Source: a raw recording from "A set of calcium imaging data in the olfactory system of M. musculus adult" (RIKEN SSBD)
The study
Two-photon GCaMP imaging in living adult mice of olfactory sensory neurons and of mitral/tufted cell dendrites in olfactory bulb glomeruli, under controlled nasal airflow and odor presentation. Series vary airflow rate, odor, dilution, and periodic versus continuous airflow.

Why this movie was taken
It is one trial of a concentration series, here octylamine 1:8100 (inferred from the file label), in a tracheotomized mouse. GCaMP3 (brighter when calcium rises) is in mitral/tufted cells; that these are glomerular dendrites is inferred. Artificial sniffing runs at one cycle per 0.6 s (inferred). Both panels show the same 509 x 24 µm strip. Top: gray fluorescence. Bottom: dF/F against the mean of 37-42 s; black no change, red +30%, yellow +80%, white +150% or more (clipped), blue -25%, cyan -50%. The excerpt has 377 frames, 0.106 s apart (each the mean of 3 scans), covering 37.0-76.9 s of a 77 s recording. Stimulus times are unknown, so the baseline is not confirmed odor-free. dF/F is blurred by 4 µm, without detector offset subtraction; motion and bleaching are uncorrected. No structures are labeled.

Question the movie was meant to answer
Does mitral/tufted fluorescence change during a trial with octylamine at this dilution, where along the strip, in which direction, and with what timing relative to the sniff cycle?

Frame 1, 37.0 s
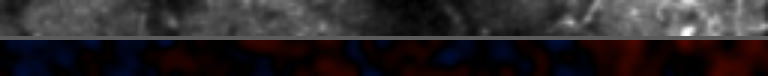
The strip probably crosses several olfactory bulb glomeruli, where mitral and tufted cells spread their apical dendritic tufts to receive glutamate from sensory axons. In the mouse, each glomerulus collects axons from neurons expressing one odorant receptor, so an odor should engage some tufts and not others. Excitation admits calcium through NMDA receptors and voltage-gated channels; GCaMP3 then brightens within about 0.1 s and fades over a few hundred milliseconds (60 and 222 ms in cultured heart cells, PMC4630588). Periglomerular and short-axon cells can inhibit the same tufts, so fluorescence could also fall. Because the tracheotomy separates breathing from nasal airflow, artificial sniffs set when octylamine, an amine, reaches the epithelium. The trial asks whether a dilute dose recruits any tufts, and whether they follow the 0.6 s cycle.

GCaMP3 fills broad, finely textured neuropil at one end and a brighter territory with thin processes and compact bright spots at the other. The dim stretch between them is probably unlabeled cell bodies, a vessel or weakly expressing tissue. The tufts now sit near their reference calcium level: deviations are small, patchy and of both signs, with a slight positive bias in the bright territory. That bias could be ongoing or sniff-driven activity, noise or slight tissue movement; one frame cannot separate these, and the reference may not be odor-free.

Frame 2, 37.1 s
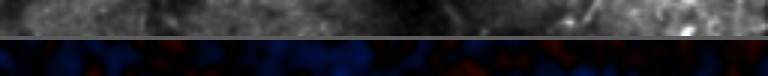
Tuft calcium probably dips slightly in two territories during this 0.1 s step, with no sign of an odor response. The bright territory loses its bias of about 4% and returns to reference, while the inner neuropil beside the dim stretch slips from just above reference to about 3% below it. The outer neuropil barely changes.

The steps are small, but each is shared across a whole territory, where averaging should reduce photon noise to about 1%. They therefore look more like calcium falling after an earlier elevation than like noise, and GCaMP3 is fast enough to show such a drop. Slight tissue movement could contribute at the neuropil border, where a small shift changes fluorescence by a large fraction, although the thin processes hold their place. One step is about a sixth of the inferred cycle, too little to reveal a rhythm, and the weak dip is not evidence of inhibition.

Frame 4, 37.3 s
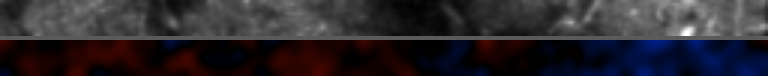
The mitral/tufted tufts now shift in opposite directions by territory: calcium probably rises in the broad neuropil while the bright territory sinks below its reference. The outer neuropil brightens first. The inner part, beyond a narrow darker gap, stays below reference for another 0.1 s and then rises too, so this neuropil may be two glomeruli with separate inputs. The bright territory dims progressively over both steps.

Deviations are small, about 4-6%, but they span whole territories, which photon noise would not do. One explanation is sniff-driven input reaching glomeruli at different phases, as reported in other mouse work. The reference averages over several inferred cycles, so a dip could simply be the low phase and need not mean inhibition. The bright spots hold their place, arguing against a large sideways shift, but a slight focus tilt could mimic this pattern. Recurrence near 0.6 s would favor sniff coupling, although airflow-linked movement could recur too.

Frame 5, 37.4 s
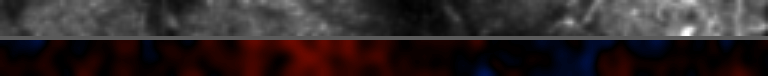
The tufts in the bright territory come back to their reference calcium level within about 0.1 s, ending the brief dip, so the dip gives no support for sustained inhibition. The broad neuropil splits further: its outer part falls back toward reference while its inner part brightens more, to about 8% above it, with the rise reaching the edge of the dim stretch.

This outer-then-inner order keeps open the idea of two glomeruli driven at different sniff phases. The recovery in the bright territory could likewise be synchronized sensory input restarting calcium entry. The outer part loses about half of its small elevation in this step, close to the fastest fall GCaMP3 is likely to report, so calcium entry there has probably stopped already; a small focus shift could add to it. The thin processes beside the bright territory remain slightly below reference. Less than one inferred sniff cycle has passed, so neither rhythm nor an octylamine response can be assigned yet.

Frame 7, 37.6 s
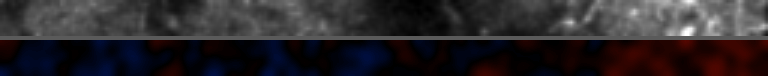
The tufts in the bright territory probably take up calcium now: after their dip they pass the reference level and stay above it for two successive frames, by about 5-8%. The rise fills the territory and stops near its edge, while the thin processes just outside stay near reference. That boundary and persistence fit shared sensory input to one glomerulus better than photon noise, although a focus change could still contribute.

The inner neuropil loses its elevation over the same 0.2 s, ending at or slightly below reference, and the outer neuropil sinks a little lower. The peaks have thus come in the order outer, inner, bright territory, as glomeruli with different sniff phases might produce. The bright territory also had a faint positive bias about 0.6 s ago, which may have been the end of the preceding cycle's peak. One possible repeat does not establish rhythm, and nothing yet marks an octylamine response.

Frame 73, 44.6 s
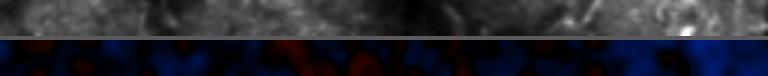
The tufts keep cycling with the inferred sniff period, and no territory shows a lasting rise attributable to octylamine. In the latest cycle, the inner neuropil's small elevation fades, the adjoining part of the bright territory peaks 0.1-0.2 s later, then the outer neuropil rises, and the inner neuropil begins rising again after about 0.6 s. This order has repeated through the seven seconds since the last note: the outer neuropil leads the inner part by about 0.12 s and the bright territory lags it by about 0.13 s. Sniff-phased input is therefore much likelier than noise. Sideways movement at this rhythm stays under 0.1 µm, too little to explain it, although rhythmic focus movement is harder to exclude.

The bright territory's level has also fallen: its far part stays at or below reference through the whole cycle, while the part nearest the thin processes still peaks slightly above it. The inner neuropil beside the dim stretch is about 4% down on average, whereas the outer neuropil and the faint tissue have lost only about 1%. Ordinary bleaching should not be so selective. Weaker sensory drive or interglomerular inhibition could lower the most strongly pulsing tufts this way; slow focus drift remains possible.

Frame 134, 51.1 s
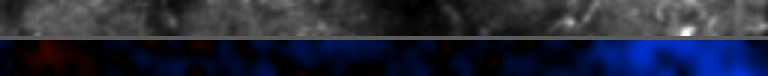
Calcium has probably fallen further in the bright territory's tufts: they now stay below reference through the whole sniff cycle, including the part beside the thin processes that still peaked slightly above it 6.5 s ago. They come closest to reference in mid-cycle, then sink to the deepest level yet, about 13% down on average. The inner neuropil beside the dim stretch has also stayed lowered, climbing only to reference at its peak and falling about 10% below it between peaks. The outer neuropil still swings around reference. The inner part is highest first, the bright territory's shallowest phase comes 0.1-0.2 s later, and the outer part is highest last. That order persists, so sniff-phased drive probably continues on top of lowered levels.

The loss is greatest in the territories that pulse most strongly with the sniff, and small in the outer neuropil and faint tissue, which makes uniform bleaching unlikely. Adapting receptor neurons would lower airflow-driven or odor-driven input this way, and periglomerular or short-axon cells could inhibit the same tufts. Local focus drift remains possible. No territory shows sustained excitation, and without stimulus timing the decline cannot be assigned to octylamine.

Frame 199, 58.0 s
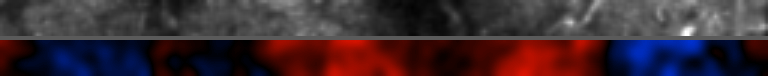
Tufts in several separate zones took up calcium abruptly at about 55.2 s, the first sustained excitation in this trial. The inner neuropil's edge beside the dim stretch jumped from below reference to nearly +40% within 0.4 s, on the rising phase of one sniff, and peaked near +50% at 56.0 s. The faint tissue followed about 0.2 s later and reached about +20%; the thin processes and a process in the narrow gap brightened too. These levels are now sagging, as adapting receptor neurons would produce: the edge swings from roughly +18% to +30% per sniff, peaking at 57.7-57.8 s. Because the edge keeps its sniff rhythm, odor arriving in the sniffed air is likelier than a change of airflow, and octylamine is the obvious candidate, although stimulus timing is unknown.

Other tufts respond the opposite way. The outer neuropil slid about 4-5% below reference and its sniff rhythm nearly vanished. The bright territory missed the rise due in the first sniff, then resumed pulsing, and its far end recovered toward reference. The rest of the inner neuropil brightened by under 10% and is close to reference again, so the inner neuropil probably holds more than one glomerulus. Periglomerular and short-axon cells could carry such lateral inhibition, but the bright territory had declined before the excitation began. Stable processes and sharp borders argue against movement.

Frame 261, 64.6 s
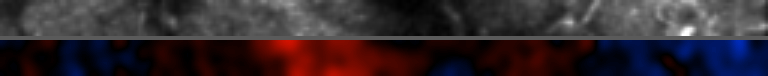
The tufts changed state at about 62 s, within one or two sniff cycles, and activity has since narrowed mainly to the inner neuropil's edge beside the dim stretch. Before that, the edge's raised level had sagged until its troughs touched reference. From about 61.6 s the faint tissue fell from near +10% to about +5%, the thin processes returned to reference, the outer neuropil regained its full sniff rhythm, and the bright territory's far end sank again. These changes largely reverse those of 55 s, after about 6.5 s, and together they fit odor removal.

The edge did not settle, however: from 62.5 s its sniff pulses grew from about 13% to 20% between trough and peak. In the latest cycle GCaMP3 climbs from about +6% to nearly +30%, locally about +40%, in 0.2 s and falls over about 0.4 s. That fast-rise, slower-decay shape, with nearby processes in place, fits repeated bursts of sensory input better than airflow-linked movement. Lingering odor, recovery from adaptation or release from inhibition could enlarge the pulses.

The bright territory stays low throughout the cycle and its far end falls as the excited zones quiet, so inhibition by those zones cannot be its sole cause.

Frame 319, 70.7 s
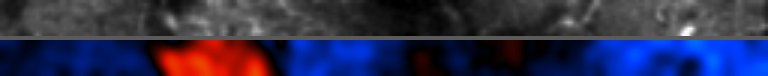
Sniff-timed calcium entry stops in all the pulsing territories at about 70.1 s. Until then the inner neuropil's edge kept pulsing by about 20%, and the part of the inner neuropil beside the narrow gap crept up to about +9%. The last peaks come at 69.7 s in the outer neuropil, 69.8 s at the edge and 70.0 s in the bright territory; the next ones, due about 0.6 s later, are missing. The edge falls to about 15% below reference by 70.7 s, the bright territory to 21-24% below and the outer neuropil to 8% below, all under their former troughs. The fall is deepest where the sniff rhythm was largest. Interrupted artificial airflow would remove drive in this pattern, and in other mouse work plugging a nostril lowers resting glomerular calcium (PMC13116878). A switch to steady flow is also possible; bleaching is too slow.

The zone beside the gap does the reverse. It is about 65-75 µm wide with sharp borders, includes a bright process in the gap, and is probably a single glomerulus. GCaMP3 climbs there from about +9% to +24%, locally +40%, over 0.5 s without a clear trough. Release from inhibition as its neighbours fall silent, steady flow or an odor change could drive it. Stable processes elsewhere argue against sideways movement.

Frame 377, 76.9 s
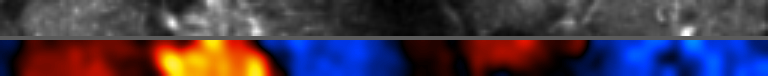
Mitral/tufted calcium has climbed much further in the excited glomerulus beside the narrow gap, and neighbouring groups have joined it without any return of the sniff rhythm in the silenced tufts. The glomerulus passed +50% by about 73 s, peaked near +65% at 74.5 s and now averages about +50%, with its brightest processes near +80% or more. The outer neuropil stayed about 9% low until 71.7 s, crossed reference near 72.6 s and reached about +15% by 74 s. The faint tissue began rising after about 71.4 s and now stands near +12%, about +20% in its most active part. The inner neuropil's edge and the bright territory stay roughly 18-23% low.

This recruitment takes seconds, unlike the sub-second jump at 55 s, so odor drawn in by one sniff is a poor fit. Slow release from inhibition, steady airflow, accumulating odor or the intrinsic bursting of external tufted cells could do it. The excited glomerulus still waxes and wanes by about 10%, but over irregular intervals near a second.

Processes brighten in place, favouring calcium over sideways movement, and a few thin processes inside the bright territory keep their brightness while the neuropil around them dims, which argues against bleaching or lost focus. The edge that pulsed at 64.6 s remains silent, so one fixed octylamine map does not explain both periods; without stimulus times the cause stays open.

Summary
Mitral/tufted tufts collect receptor-specific sensory input within glomeruli, while local interneurons can inhibit them; GCaMP3 reports the resulting calcium.

From 37 to 55 s tufts in the outer neuropil, the inner neuropil and the bright territory pulsed once per 0.60 s, in that order, each about 0.12 s after the one before. Levels drifted down most where pulses were largest. At about 55.2 s calcium jumped in the inner neuropil's edge, peaking near +50% at 56.0 s, and rose in the faint tissue to about +20%, while the outer neuropil dipped and nearly lost its rhythm. These responses sagged and largely reversed at about 62 s, but the edge's pulses then grew. At about 70.1 s the rhythm stopped in all three territories; the edge and bright territory fell to roughly 18-25% below reference. The glomerulus beside the narrow gap then climbed to about +50-65% within 3-4 s, followed by weaker rises in the outer neuropil and faint tissue.

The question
The movie answers partly. Fluorescence clearly changes, in both directions and by location. Excitation from 55.2 to about 62 s is strongest at the inner edge and in the faint tissue, with the opposite change in the outer neuropil. Sniff timing is strong until 70.1 s, with stable phase differences between territories, and is then replaced by slow changes that excite the gap glomerulus and leave the edge and bright territory low. Sizes are probably underestimated, most in dim tissue, because the detector offset was not subtracted.

The 55.2-62 s episode begins and ends abruptly while the sniff rhythm continues at the edge, as odor delivery would produce; the 70.1 s arrest looks more like an airflow change. Without stimulus times or a no-odor trial, neither can be assigned to octylamine, and the baseline was odor-free only if odor began later. Sideways movement is too small to explain these changes; focus drift may add to the slow decline.

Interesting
1. The edge's sniff pulses grew from about 12-13% before 62 s to 20% afterward, when the other responses had largely ended. Lingering odor, recovery from adaptation or release from inhibition could cause this. The change is clear at this site; its cause is uncertain. Logged odor valves and a clean-air trial would separate these.

2. At 70.1 s each sniff-driven territory lost calcium in proportion to its earlier rhythm. This suggests that airflow itself sustains much of their resting calcium, as nostril plugging lowers it in other mouse work (PMC13116878). I am fairly confident that airflow changed, but stopped and steady flow look alike here. Recorded airflow, odor-free pauses and a calcium-insensitive reference dye would test it.

3. Different glomeruli were excited after 55 s and after 70 s, the first within 0.4 s and the second over seconds. The slow group may be released from inhibition when its neighbours fall silent, or driven by a second stimulus. The contrast is clear, the mechanism a guess. Repeated trials, simultaneous sensory-axon imaging and local GABA receptor block would help.

